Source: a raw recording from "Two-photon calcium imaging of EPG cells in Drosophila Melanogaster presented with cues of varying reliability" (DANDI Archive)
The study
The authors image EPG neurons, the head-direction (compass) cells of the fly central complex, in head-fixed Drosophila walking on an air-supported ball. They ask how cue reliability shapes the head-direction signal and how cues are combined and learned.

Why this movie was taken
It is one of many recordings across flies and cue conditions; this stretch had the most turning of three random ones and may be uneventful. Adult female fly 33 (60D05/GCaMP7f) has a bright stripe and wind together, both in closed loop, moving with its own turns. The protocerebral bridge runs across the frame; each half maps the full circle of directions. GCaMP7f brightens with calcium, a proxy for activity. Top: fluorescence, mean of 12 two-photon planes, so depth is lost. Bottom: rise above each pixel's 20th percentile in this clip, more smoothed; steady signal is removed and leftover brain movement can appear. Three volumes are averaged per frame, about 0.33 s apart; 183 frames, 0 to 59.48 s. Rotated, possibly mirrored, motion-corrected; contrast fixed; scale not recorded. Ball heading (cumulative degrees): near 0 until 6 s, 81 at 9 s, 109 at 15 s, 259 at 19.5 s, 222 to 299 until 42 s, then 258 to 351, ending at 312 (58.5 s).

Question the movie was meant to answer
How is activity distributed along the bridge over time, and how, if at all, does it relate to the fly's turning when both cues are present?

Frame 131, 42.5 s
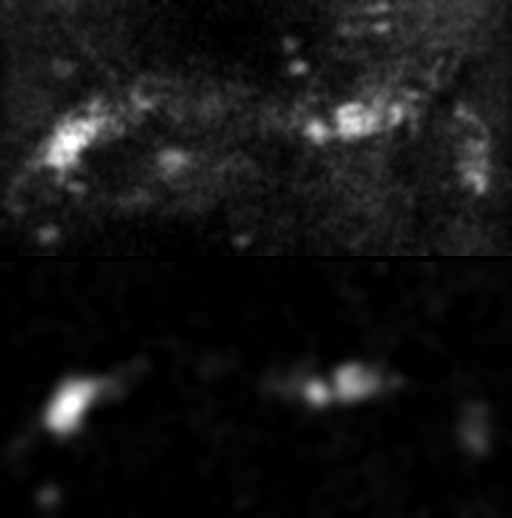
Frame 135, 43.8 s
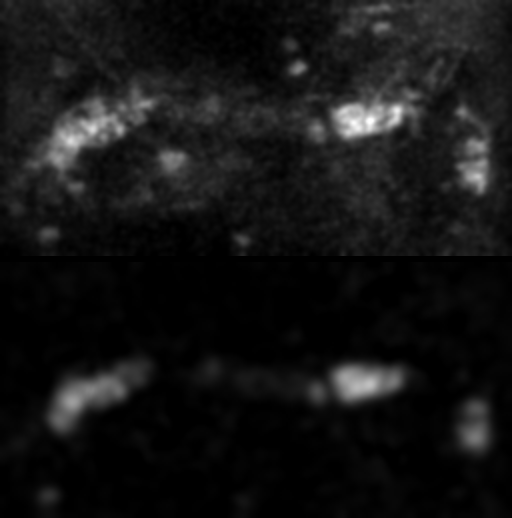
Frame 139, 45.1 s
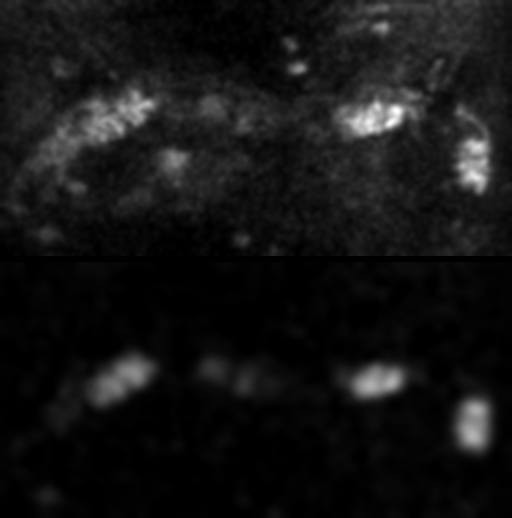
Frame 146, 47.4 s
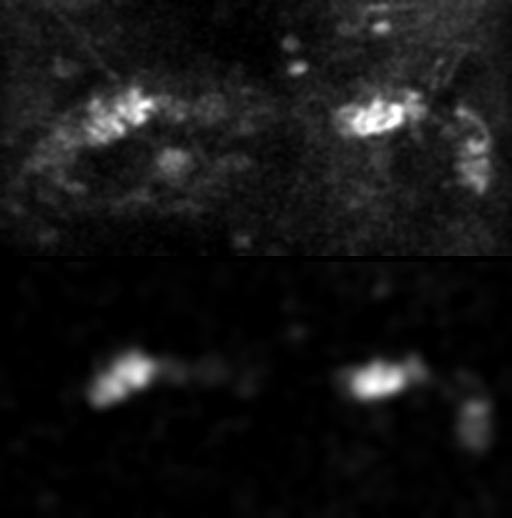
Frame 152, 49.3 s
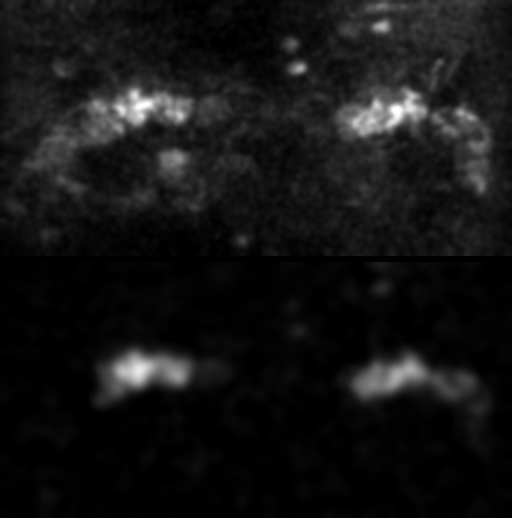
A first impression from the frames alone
EPG network holds two separated activity peaks for about 3 s before one wins. From about 43.8 s both halves carry two active regions. By 45.1 s the seam cells between them are quiet, so this is not a single bump straddling the wrap. The far tip and its inner neighbour brighten during the episode, so slow GCaMP decay of an old bump cannot explain it alone. A ring attractor with broad inhibition normally suppresses a second peak. The main peak lies over the cells active at the starting heading, and the fly is nearly back at that heading (347°). The second peak lies roughly where the slipped estimate would have gone with the turn. The frames show the two peaks; competition between cue-anchored and self-motion estimates is inference. The weakness of the medial counterpart is the main caution.

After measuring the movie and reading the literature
Fly compass briefly points two ways, then resets
Once, for just under two seconds, the head-direction cells of one walking fly carried two separate activity peaks about 130 degrees apart, after which the compass was aligned with the fly's heading much as it had been about 40 seconds earlier.

EPG neurons normally carry one activity bump, seen as one copy in each half of the protocerebral bridge. In this fly the halves behave as matched copies (sector correlations 0.82-0.98 with the episode left out), so real activity should appear twice.

The claim I keep is one event in one of six movies. Between about 44.1 and 45.8 s two peaks appear in both copies. Scaled to their own ranges, B and D reach 0.59-0.86 while the sectors between them average 0.06-0.21 on both sides of the ring. The weak medial counterpart that worried the first reader is there: 29 rising to 41 grey levels against a resting spread of 1.4. The second peak grows, so calcium decay does not explain it, and landmarks do not move more than usual. A single-bump curve fails in 10 of 15 frames around the event and in 0 of the other 168. Two other flies with clean recordings show no such frames. Three other movies could not settle it; one, from the same fly, also has poor single-bump fits, but with a broad bump. The reader's '3 s before one wins' becomes under 2 s, then partial merging.

What was seen around it: the bump's alignment with heading began near +95 degrees, slipped to between -90 and -174, and after the event was +67 to +90. At the event, heading was about 345 degrees. The starting alignment predicts the B2 peak well; the slipped alignment predicts the D peak only loosely. I infer that a cue-linked estimate replaced a slipped, self-motion-carried one, but no cue was manipulated. B1 was already active before the turn and D had been active shortly before, so neither peak is uniquely explained. Conflict between stripe and wind maps, which this protocol can create, would look similar.

Could processing have made it? Averaging three volumes could blend one bump jumping faster than 0.33 s; this is not excluded. Averaging 12 planes loses depth, but would have to mislead equally in both halves. Scaling each sector to its own range enlarges the dim medial D, though its rise is clear in grey levels. The clip was chosen for its turning and the event was picked out by eye, so it gives no rate.

The source paper uses one bump per time point and discards poor fits; I found no two-peak description in the passages searched. The nearest opened study reports continuous rotation in mouse resets. Key fly papers could not be opened. What remains as possibly new is the bimodal form of one unprompted return.

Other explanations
(1) Two cue-tied maps (stripe versus wind). Seen: this block pairs two cues; the paper reports flies whose two cues push the bump to opposite locations. Predicts two fixed positions. Against: volumes 3352-3900 at 9.18 Hz is 6-7 min into the 800 s block, when conflict should have lessened (inference). Not tested; about 20%.
(2) Fast alternation of one bump, blurred by three-volume averaging and slow GCaMP. For: frame-to-frame changes of B2 and D1 are weakly anticorrelated (-0.32, -0.07). Against: intermediate sectors are quiet. Jumps faster than 0.33 s are not excluded; about 12%.
(3) Spontaneous broadening and break-up of a weak bump without competing estimates. For: frame 134 is active across D-S-A-B1, then the centre falls. Against: the later offset matches the starting one. About 10%.
(4) Indicator decay, motion, neuropil or one broad bump. Against: D rises, landmarks stable, both copies agree, gaps quiet, one-bump fit fails. About 3%.

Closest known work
Nearest opened: PMC10060160 (passages): mouse head-direction cells after an imposed landmark shift; in all cases resets were a 'continuous rotation', with lower gain. Same topic of reset; differs in species, imposed shift and no split.
PMC12321575 (opened): same data; cue conflict and offset change, one-bump description.
PMC11365315 (passages): ring-attractor model, averaging for small conflicts, winner-take-all for large. Model only.
PMC13450861 (passages): model of visual reset; large resets briefly overcome attraction to the ring. Model only.
PMC5440168 (passages): one EPG bump per bridge half; says cue jumps can reset the bump, citing Seelig and Jayaraman 2015 and Kim et al. 2017.
PMC9584540 (abstract only): theory of multi-bump rings.
From memory, leads only: Kim et al. 2017 drove a second bump optogenetically; Seelig and Jayaraman 2015 describe resets. PMC4704792 and PMC7753972, tried as likely ids, were not in the open collection.
Left as possibly new: two peaks within each bridge half, in a closed-loop block without an imposed cue shift, at a return of alignment.

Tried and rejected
One wide bump across the seam (gaps quiet, fits fail). Medial counterpart absent (it is present). Image shift. Fly 33 wind-only as a replicate: many detector hits involve a clipped region at the left end of the path; the cleaned sectors do not show a two-peak pattern agreed by both halves. Fly 37 detector hits: missing glomeruli. BIC preference as sole evidence (also met in frames 108-127). Edge of the visual display as trigger: the panorama covers 360 deg, with one upper panel missing. Not run: raw unaveraged volumes and per-plane images (not supplied) and fine heading.

